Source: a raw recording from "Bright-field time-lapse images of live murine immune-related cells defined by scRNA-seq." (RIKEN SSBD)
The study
The depositors filmed single live mouse cells, then isolated each with an automated cell picker and assigned its type by single-cell RNA sequencing. One set covers three cell lines (T cell, leukemia, hematopoietic progenitor); the other covers primary CD4+ T, CD8+ T and B cells from blood.

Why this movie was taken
It is one recording of many in a collection that pairs label-free movies of single cells with their sequenced type; it was not chosen for any event. It shows one cell assigned to the T cell line, from the three-line set, apparently imaged as a mixture (inferred from the file name). Greyscale bright field, one focal plane, Nikon Ti2-E, 20x objective; there is no reporter, and brightness is optical contrast that depends on focus. 30 frames, 1 min apart, 0 to 29 min. The field is 32 x 32 µm, enlarged 4x from 100 x 100 pixels (0.08 µm per pixel as shown), so fine detail is limited. Contrast is fixed; no frames were dropped or averaged. The crop appears re-centred on the cell in each frame, so travel cannot be read. No treatment or control is recorded; medium, temperature and substrate are unknown.

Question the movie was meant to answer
What do the shape, outline and internal texture of this cell look like over 29 min, and do they change?

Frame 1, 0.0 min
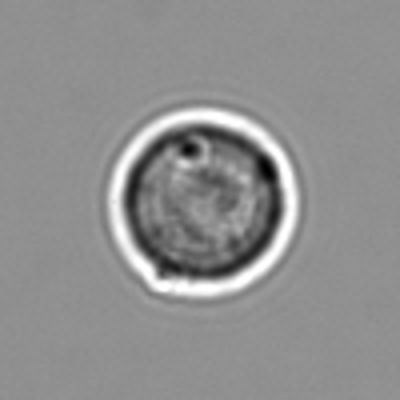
This is a single mouse cell from a cultured T-cell line, typed by sequencing after filming. In lymphoid cells generally, a large nucleus fills most of the volume, leaving a thin rim of cytoplasm that holds mitochondria, vesicles and lipid droplets. Beneath the membrane, a contractile actin-myosin cortex sets up tension that rounds an unattached cell. Where the cortex weakens, pressure pushes out a bleb; where actin polymerises, the membrane protrudes or ruffles. With no label or treatment, the movie asks how much of this surface and internal activity one cell shows over half an hour.

At the start the cell is almost perfectly round in outline, about 12.6 µm across inside its bright refractive rim, as expected if cortical tension outweighs protrusive activity; there is no spread lamella or elongated, migrating shape. The outline breaks at one place, where a small blunt bump lifts the lower edge; it could be a bleb, a short ruffle or attached material, and only its behaviour over time will tell. A compact, highly refractive body near the upper margin is probably a lipid droplet or vesicle, and a second dense patch lies against the cortex about 6 µm away. The mottled interior probably mixes nuclear chromatin with overlying organelles, but no nuclear boundary can be drawn with confidence. The continuous, sharp rim suggests an intact cell, though it does not prove viability.

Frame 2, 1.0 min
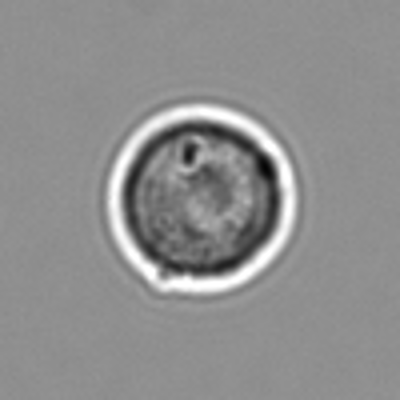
The cell keeps its round, tensed shape while its contents rearrange within a minute, so the interior is mobile under a fairly steady cortex. The refractive body near the upper margin has gone from round to elongated, pointing toward the cell centre. A single lipid droplet would normally be held spherical by surface tension, so this is more probably a deformable vesicle, or two small bodies that were stacked in depth and now lie side by side; tilting of an elongated body would look the same in one focal plane. The finer mottling has also shifted, as expected if organelles are jostled by motors and thermal motion, though a slight focus change could add to it.

The lower bump persists at the same site, somewhat narrower and more pointed. It has neither swollen nor been pulled back in, which gives no sign of a rapid bleb cycle, but one-minute sampling could miss one. The dense cortical patch has stayed put, so the cell has not rolled appreciably in the plane of view.

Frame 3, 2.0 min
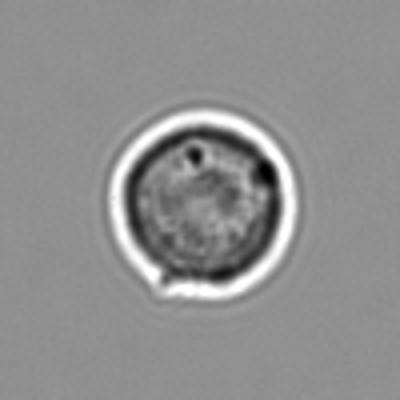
The cell stays rounded under cortical tension, while the refractive body near the upper margin shortens back to a compact, slightly teardrop shape. Because the elongation reversed within a minute, tumbling of an elongated body or two small bodies sliding over one another now seems likelier than lasting deformation or fission of a vesicle. A faint spot beside it could be a second body out of focus.

The dense patch at the cortex looks larger and reaches further inward. Organelles may be gathering there, or an existing body may have turned or come into focus. The interior mottling is also coarser, so a small focal shift could contribute to both changes.

The lower bump has persisted for three frames and now has a dark, narrow core cutting across the bright rim, with the neighbouring edge flattened. This fits a small, stable protrusion or attached material better than a bleb, which typically swells smoothly and retracts within a minute or two.

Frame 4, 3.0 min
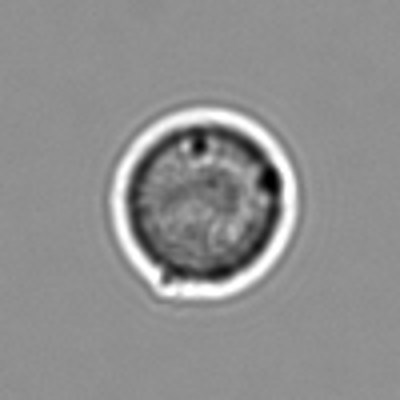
The cell keeps its rounded, tensed form while the refractive body moves about 0.6 µm outward and now sits against the dark inner edge of the rim. It has become round again, which fits a compact droplet or vesicle whose earlier elongation came from tilt or overlap. Motor transport or passive jostling could each carry it that far in a minute.

The dense cortical patch has slid about 0.8 µm along the margin and remains large, so its growth last minute was not a one-frame flicker. Both bodies have shifted in the same angular sense, by roughly 5° and 8°, while the lower protrusion holds its place. A turn of the whole cell in the plane of view would have carried the protrusion too, so the contents have probably shifted beneath the surface, or the cell has tilted slightly in depth. The separate dark areas inside have given way to a vague curved band, which could reflect shifted organelles or nuclear folds, or a change of focus.

The protrusion keeps its dark core, but the edge beside it has filled out into a blunt corner, suggesting minor local remodelling of the membrane with no bleb cycle visible.

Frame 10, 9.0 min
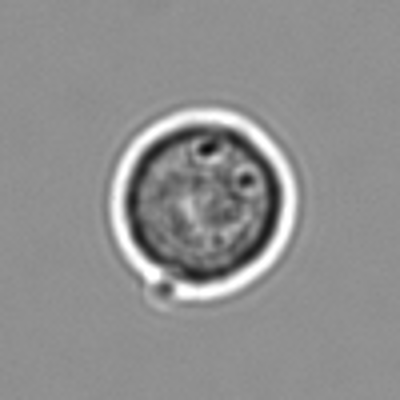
The cell stays round but swings one way and back while its two refractive bodies draw closer, from about 6 to 4 µm apart. The surface protrusion jumps about 10° (1 µm) along the margin between 3 and 4 min, holds there to 6 min, and has returned by 9 min. The upper body swings in the same sense, about 20° by 6 min, then partly back, so the surface and at least some of the contents probably turned together and reversed. The lower body joins only by a few degrees.

The body that formed the dense cortical patch has moved nearly 2 µm inward and now stands clear of the margin as a compact, haloed spot. This makes it probably a single droplet or vesicle like the upper one; its earlier apparent growth, read as possible organelle gathering, was more likely overlap with the dark margin. The altered spacing means that in-plane turning is not enough: motor transport, cytoplasmic jostling or some rotation in depth must contribute. At 5 and 6 min the cortex beside the two bodies flattens slightly, by about 0.3 µm, then rounds up again.

At the lower edge, the protrusion has become a distinct rounded knob, with its dark centre about 0.8 µm farther out and the rim interrupted at its base. It could be a slow bleb, a budding vesicle or an attached particle turning into view. Its persistence at one site argues against rapid bleb cycling, and it still touches the cell, so no shedding has occurred.

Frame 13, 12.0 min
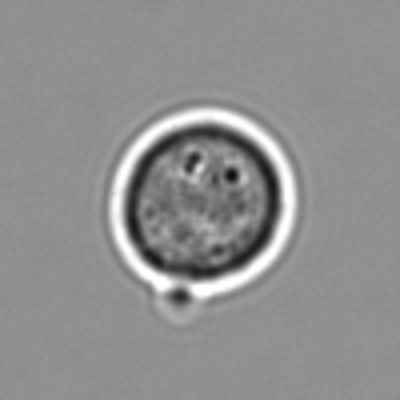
The whole cell is probably turning slowly, carrying its contents and surface knob together. The knob slides steadily about 1.4 µm along the margin, roughly 11°, and both refractive bodies move in the same angular sense by more, about 15° to 20°. They also shift inward by about 1 µm, and their spacing falls from 4 to just over 3 µm, so some tilt in depth or independent organelle transport must add to the in-plane turn.

The upper body now shows two touching lobes, which supports two small droplets or vesicles viewed at changing angles.

The knob's pale outline widens from frame to frame, its area roughly doubling, and its edge reaches about 0.7 µm farther out. Because the knob grows while the cell is turning, an attached particle or vesicle rotating toward the plane of focus would explain it; a slowly filling bleb or budding vesicle remains possible. It still touches the cell. The rest of the cortex stays round and continuous, and the fine internal mottling only fluctuates, showing no directed change.

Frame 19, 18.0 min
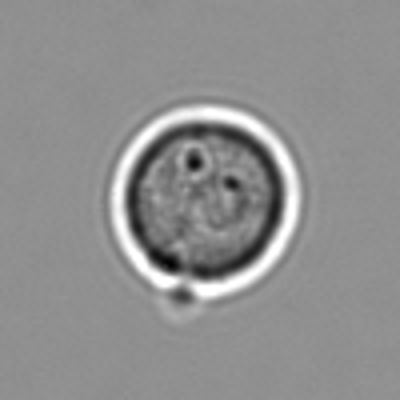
The cell holds its rounded, tensed shape while its contents keep moving, and the turning described at 12 min has not continued. The surface knob stays within about 5° of the same site, yet the line joining the two refractive bodies swings back and forth by roughly 20°, so they probably shift independently within the cytoplasm or with small tilts in depth. Their spacing wavers between about 3 and 4 µm. The upper body separates into two lobes and then looks compact again; after earlier reversals, this suggests overlap in depth more than fusion.

A diffuse dark body inside the cell near the knob appears to move about 2 µm to the margin between 15 and 18 min, where it forms a dense patch. It could be an organelle carried or jostled to the cortex, or one coming into focus.

The knob's pale outline has stopped enlarging and holds its size and contrast, though its dark centre pales somewhat; this weakens the idea of a steadily filling bleb. A pale gap interrupts the dark margin at its base, but this cannot show whether cytoplasm connects them.

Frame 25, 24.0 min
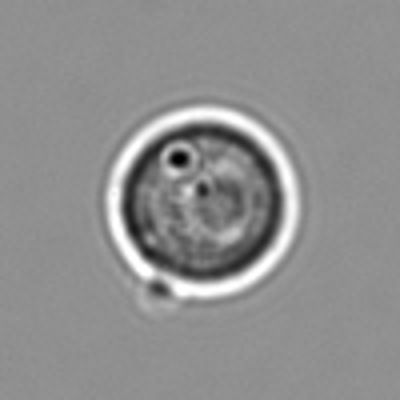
The round, tensed cell has probably shifted its orientation again, this time partly by rolling in depth, so the pause noted at 18 min was temporary. The knob travels about 1.9 µm along the margin, with small reversals. The dense patch beside it makes the same moves, staying about 19° away from 18 to 23 min, so knob and patch probably ride on one cortex that turns as a unit. The upper refractive body moves about 1 µm toward the same side of the cell and the lower body about 2 µm, to near the cell centre. Because the knob and upper body turn in opposite senses about the cell centre, a flat spin cannot explain this, and organelle transport beneath the cortex may contribute.

The upper body ends round and compact with a complete halo, again favouring tilt or overlap over lasting fusion. Beside the lower body, a broad grey domain 3–4 µm wide persists from about 20 min; it could be a nuclear region or an organelle cluster, made clearer by rotation or focus.

The dense patch fades by 24 min. The dark margin beneath the knob closes while the knob neither grows nor retracts, further weakening the bleb interpretation, though attached material and a stable vesicle remain possible.

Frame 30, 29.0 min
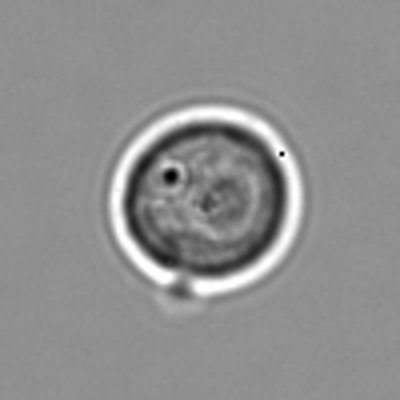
The cell turns again, and this time its contents and surface knob move in the same angular sense. The knob slides gradually, about 0.7 µm along the margin by 27 min and another 0.7 µm by 29 min, 11° in all. The dense patch beside it reappears at 26, 28 and 29 min, so its fading at 24 min was not loss, and it has moved with the knob by about the same angle, as a mark on the same cortex would. The upper body sweeps about 25°, so in-plane rotation of the surface probably combines with depth roll or independent transport inside.

That body looks elongated at 26 and 27 min, along different axes, then round again, as expected of a tumbling pair. The lower body weakens within the persistent grey domain, probably leaving focus. The outline becomes very slightly oval from 27 to 29 min, about 5–7% longer than wide, too little to call polarisation. The isolated black dots on the rim are probably saturation artefacts, not particles.

Over 29 min, the cell shows no division, spreading or obvious bleb cycle. The knob remains attached and its nature unresolved, while a stable, rounded outline encloses a mobile interior.

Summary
A free lymphoid cell stays round when its actin-myosin cortex is under tension and little protrusion opposes it, while motors and thermal motion stir its contents. This T-line cell fits that picture, though the movie measures neither tension nor motors. Its body stays about 12.5–12.8 µm across from 0 to 29 min, without spreading, polarising or dividing. At one surface site, a blunt bump at 0 min becomes a narrow protrusion by 2 min and a distinct knob by 9 min. The knob's pale outline widens to about 12 min, then stops growing, and the knob remains attached. Inside, two refractive bodies, probably droplets or vesicles, close from about 6 to 3–4 µm apart between 3 and 12 min and stay there; the lower one fades by 29 min, probably leaving focus. The cell seems to rock: the knob swings about 10° one way between 3 and 4 min, turns back by about 20° from 6 to 12 min, and shifts again after 19 and 25 min. The upper body mostly follows, but from 18 to 24 min it moves the opposite way, so depth roll or organelle transport must be added.

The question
The cell is round with a smooth, continuous margin, except at one knob. Its interior is finely mottled, with two compact refractive bodies and, from about 20 min, a broad grey domain. Overall shape and size barely change (compare 0, 18 and 29 min); the outline is only 5–7% oval at the end. Local outline does change: bump at 0 min, notched protrusion at 2 min, knob at 9 min and later. Internal texture rearranges from minute to minute, with no clear directed trend. The movie answers clearly for overall shape, but only partly for outline and texture, because rolling or a focus shift could mimic knob growth and internal change. One cell cannot define its type: three other T-line cells from the set are less round, and their outlines change about three to eleven times as much per minute. This cell is the quiet one of the four, whether resting, rounded or in poor health.

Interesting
1. The knob persists for about 20 min after becoming distinct, too long for a typical bleb, which retracts over 1–2 min (PMC4632591). Its growth coincides with turning of the cell, so it may simply have rotated into view. It could be a stable vesicle, debris or, more speculatively, a midbody remnant. I am confident it persists, not what it is. Membrane dye, annexin V and CEP55 or MKLP1 staining, with z-stacks, would separate these.

2. The surface may turn as a unit while the interior moves differently. From 18 to 23 min the knob and a dense cortical patch keep about 19° apart as both move, while the upper body goes the opposite way; by 29 min that body has swept about 25° to the knob's 11°. Confidence that knob and patch share one cortex is moderate; that the interior slips beneath it is low, since depth roll could explain it. Surface beads, a nuclear dye and fast 3D imaging, with or without nocodazole, would test it.

3. The grey domain, still visible at 29 min inside a pale arc, may be a nuclear region or organelle cluster. Confidence in its persistence is moderate, in its identity low. Hoechst, MitoTracker and a Golgi marker in the same cell would identify it.

